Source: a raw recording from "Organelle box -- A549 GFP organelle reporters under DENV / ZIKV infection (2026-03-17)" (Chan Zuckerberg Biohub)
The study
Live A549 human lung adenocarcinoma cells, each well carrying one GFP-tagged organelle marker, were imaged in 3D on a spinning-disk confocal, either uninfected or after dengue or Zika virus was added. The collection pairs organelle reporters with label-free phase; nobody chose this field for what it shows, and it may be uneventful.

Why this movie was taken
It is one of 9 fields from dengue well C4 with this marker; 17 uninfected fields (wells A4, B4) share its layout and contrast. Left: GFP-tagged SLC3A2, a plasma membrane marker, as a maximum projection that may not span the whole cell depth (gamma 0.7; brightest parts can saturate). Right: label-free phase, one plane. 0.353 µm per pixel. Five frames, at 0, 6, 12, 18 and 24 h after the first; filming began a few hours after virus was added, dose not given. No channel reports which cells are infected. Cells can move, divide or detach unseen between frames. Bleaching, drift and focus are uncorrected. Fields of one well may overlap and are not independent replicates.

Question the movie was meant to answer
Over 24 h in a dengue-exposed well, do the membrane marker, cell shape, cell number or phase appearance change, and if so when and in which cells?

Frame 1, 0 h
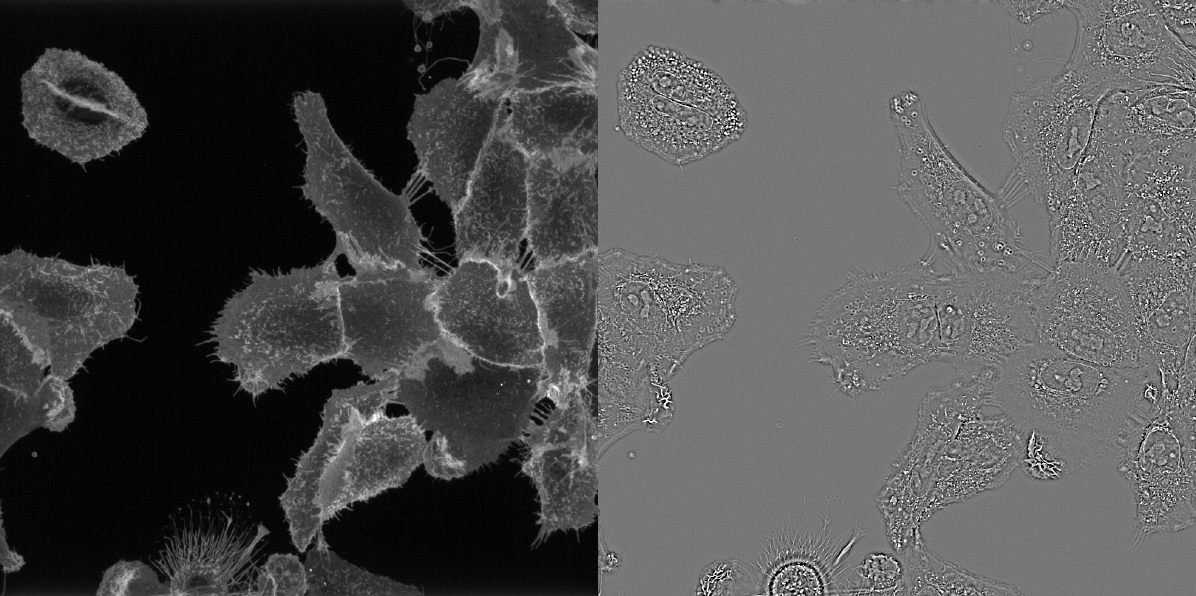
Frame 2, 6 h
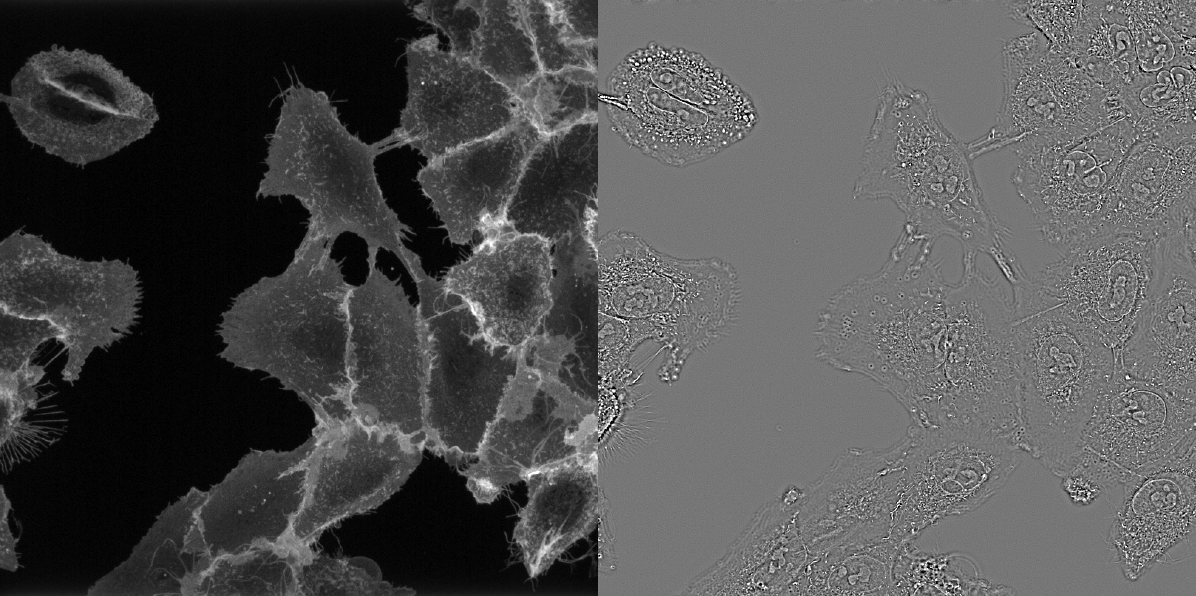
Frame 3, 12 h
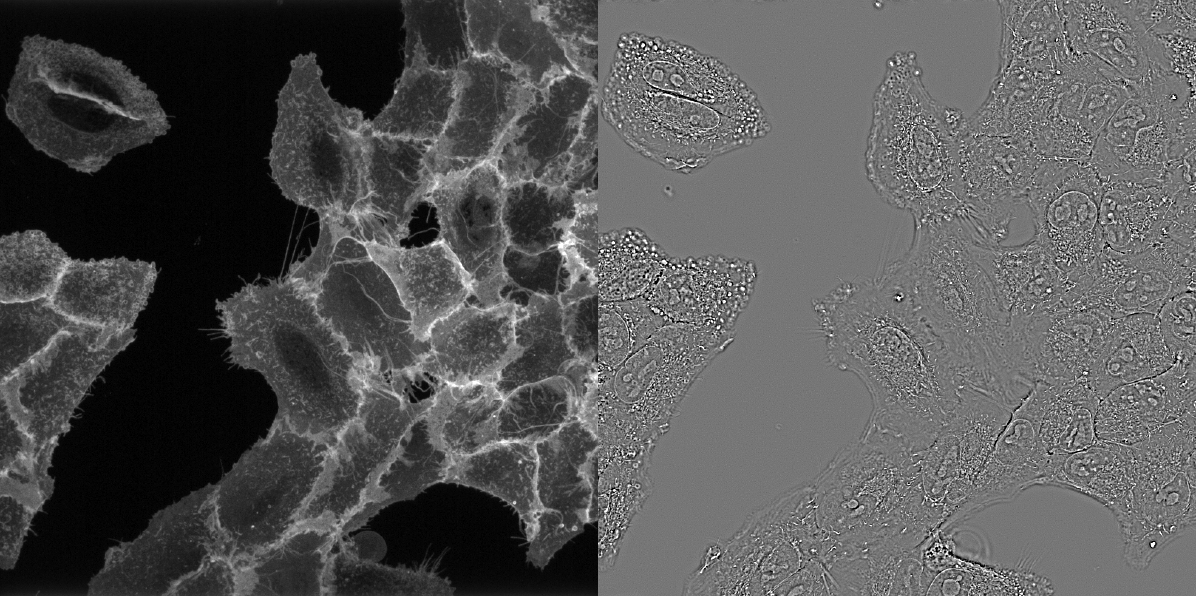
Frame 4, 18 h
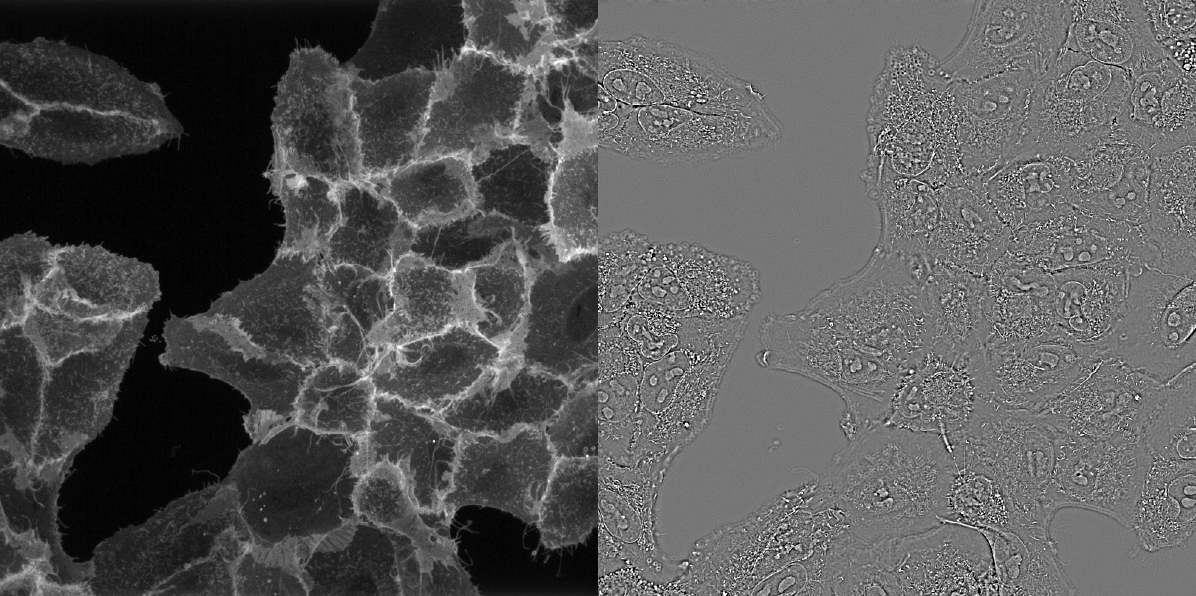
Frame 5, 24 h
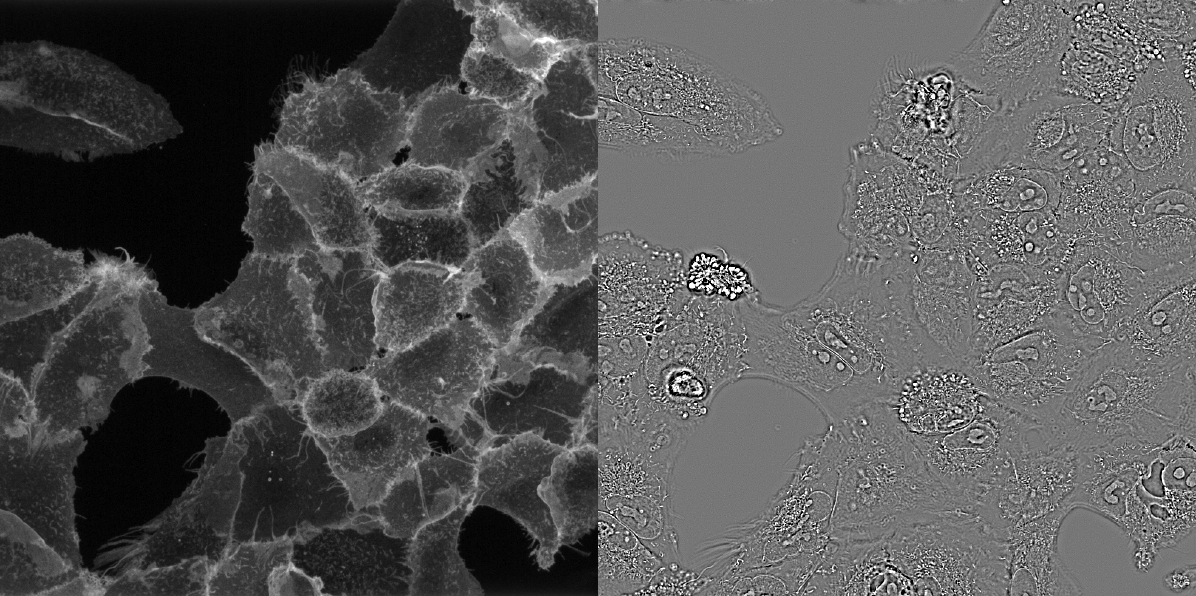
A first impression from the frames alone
Compact granular cells at 18 h mark the places where clumps or a rounded cell appear at 24 h. Seen: at 18 h, phase granules crowd cells at all three sites. At 24 h two sites carry large refractile clumps and the third holds a round, densely microvillous, granular cell. The isolated pair was just as granular until 12 h, but it flattened, lost its granules and survived. Inference: granular, compact cells may face a fork between respreading and rounding or death, so granularity would be an early sign of stress. The notes treat granules and clumps separately. With 6 h gaps, identity across frames rests on position alone, and three sites could match by chance.

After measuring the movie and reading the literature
Grainy cells and later clumps: link unproven
In one dengue-exposed field two of the three grainiest of 34 cells at 18 h sit where dead-looking clumps appear at 24 h, but in a second field the one clump formed where one of the smoothest cells had been and none of the four grainiest cells left a clump, so graininess cannot yet be called a warning sign.

Not tested: blind scoring of every cell, true tracking and a death or infection marker. Without these the claimed fork between respreading and death cannot be decided.

What is seen. Two large refractile clumps appear between 18 and 24 h at the island tip and in the left group. At the left, a grainy cell is replaced by a condensed, microvillous, membrane-bright cap, as if it collapsed in place. At the tip, a cell border has vanished and continuous membrane signal lies at the clump site; a neighbour may have spread in, or debris may have settled. The two cells rank second and third of 34 for phase grain at 18 h.

What does not fit the description. Both cells were spread, not compact. The third site was already compact, ranks tenth, and still shows a nuclear outline at 24 h. A further refractile body rests on an intact cell. The isolated pair spread and lost rim beads while its inner texture stayed.

Does grain forecast clumps? The two per-cell fields disagree. In DENV_7 the only high-contrast clump I could assign formed where a flat, smooth cell ranked 31 of 33 had been, and 0 of the 4 grainiest cells had such a clump at their positions. Pooling the fields, 2 of 8 grainy cells against 1 of 59 others were followed by clumps. That leans toward the claim (hand-calculated p about 0.04), but falls to 1 of 8 against 2 of 59 with a smaller disc, and every positive lies in the field that prompted the idea. Across 12 sites in five movies, 9 had high prior grain, although a fairer local test shows weak enrichment, including in uninfected wells. Equally grainy 12 h cells away from the edge gave no clump at 18 h. I therefore judge it undecided, more likely local coincidence (65%) than a modest real association (35%).

Could imaging make it? A single phase plane changes grain with height and focus, and a projection cannot say whether a clump lies on or in a cell. These can affect the ranks, not the strong clumps.

A by-product: in 3 of 3 dengue fields but 0 of 3 uninfected fields the strongest phase contrast exceeds a threshold at 24 h. It is one dengue well, the threshold was chosen after looking, and weaker round bodies occur uninfected, so no virus effect is shown.

The record reports no result. Label-free early death signs are known; nearest opened is PMC3269420, with PMC6994697 on death morphology. Only the specific six-hour lead in spread dengue-exposed cells would be new.

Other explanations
1. A modest real association in a subset, about 35%. Counts from a check (35 px, top four per field, two fields): 2 of 8 grainy cells versus 1 of 59 others were followed by a clump (hand-calculated exact one-sided p about 0.04); 3 of 8 versus 1 of 59 if the lost lobed cell is counted (about 0.004). This goes against my reading. But with a 25 px disc it is 1 of 8 versus 2 of 59 (about 0.3), all positives come from the field that suggested the idea, and marking was not blind.
2. Clumps drifted in: likely for B2, which lies over an intact cell; possible for A; unlikely for B, with its microvillous cap. 
3. C is an ordinary compact interphase or respreading cell, rather than mitotic or dying: favoured, since a nuclear outline persists; not proven.
4. Focus or plane: can alter grain ranks and the pair's rim beads, not create the strongest clumps.
5. Dengue causes the 24 h clumps: 3 of 3 dengue versus 0 of 3 uninfected fields above 85 at 24 h, but one dengue well, threshold set after looking, and rounded or refractile bodies are visible in all 3 uninfected fields by 24 h.

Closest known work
Nearest opened: PMC3269420: early phase response forecasts neuronal death within tens of minutes, checked by trypan blue. Same: a label-free sign before death. Different: neurons, glutamate, cell volume rather than grain. 
PMC6994697 (opened): phase density and a dynamic score detect and classify death in prostate-line cells under drugs, with rounding and blebbing; no virus.
PMC9047449 (opened): phase features during apoptosis and necrosis over 2-4 h.
PMC11180103 (opened): label-free scoring of viral cytopathic effect, including A549 with adenovirus; no per-cell forecast in passages read.
PMC8552732 (opened): rounding of amoebae infected with giant viruses.
PMC9640912 (opened): live dengue imaging in U2OS, ER expansion; no match for death words.
PMC3966871 (opened): dengue A549 proteome, no phase morphology in passages read.
PMC5618009 (not opened, listed): flavivirus apoptosis review.
Left as new, if it held: grain in still-spread dengue-exposed A549 cells about 6 h before clumping. It is not established here.

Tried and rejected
Pixel test over 12 clump or round-cell sites in 5 movies: 9 of 12 had prior grain at or above the 75th percentile, which favours the claim. It is biased because sites fall on cell bodies and one uninfected site had a clump nearby already. The fairer best-within-40 px test gave percentiles 82, 80, 76, 57, 14, 96, 66, 56, 77, 98, 53, 60: only weak enrichment, dengue and uninfected alike.
GFP registration gave shifts up to about 2 px in the main movie, but with errors of 0.41-0.53, so it is weak evidence against drift.
Threshold 70 separates 24 h fields too (dengue 1.48, 1.11, 0.62%; uninfected 0.43, 0.05, 0.27%), but also flags living beaded cells; uninfected2_3 reached 0.06% above 85 at 6 h and 0.01% at 12 h. DENV_2 had 0.01% above 85 at 6 h.
GFP loss as a death criterion failed: projection merges the clump with membrane beneath.
Raw-data processing: the phase is one reconstructed plane, so height and focus change grain and rim beads; the GFP maximum projection may miss depth and cannot place a clump above or within a cell; 6 h sampling hides fates. Saturation is negligible in GFP, but 7-16% of clump phase pixels at A, B, B2, D7 and D2 are near the upper limit. These could produce part of the grain ranking, not the bright clumps themselves. Searches for prior granularity gave no direct match.

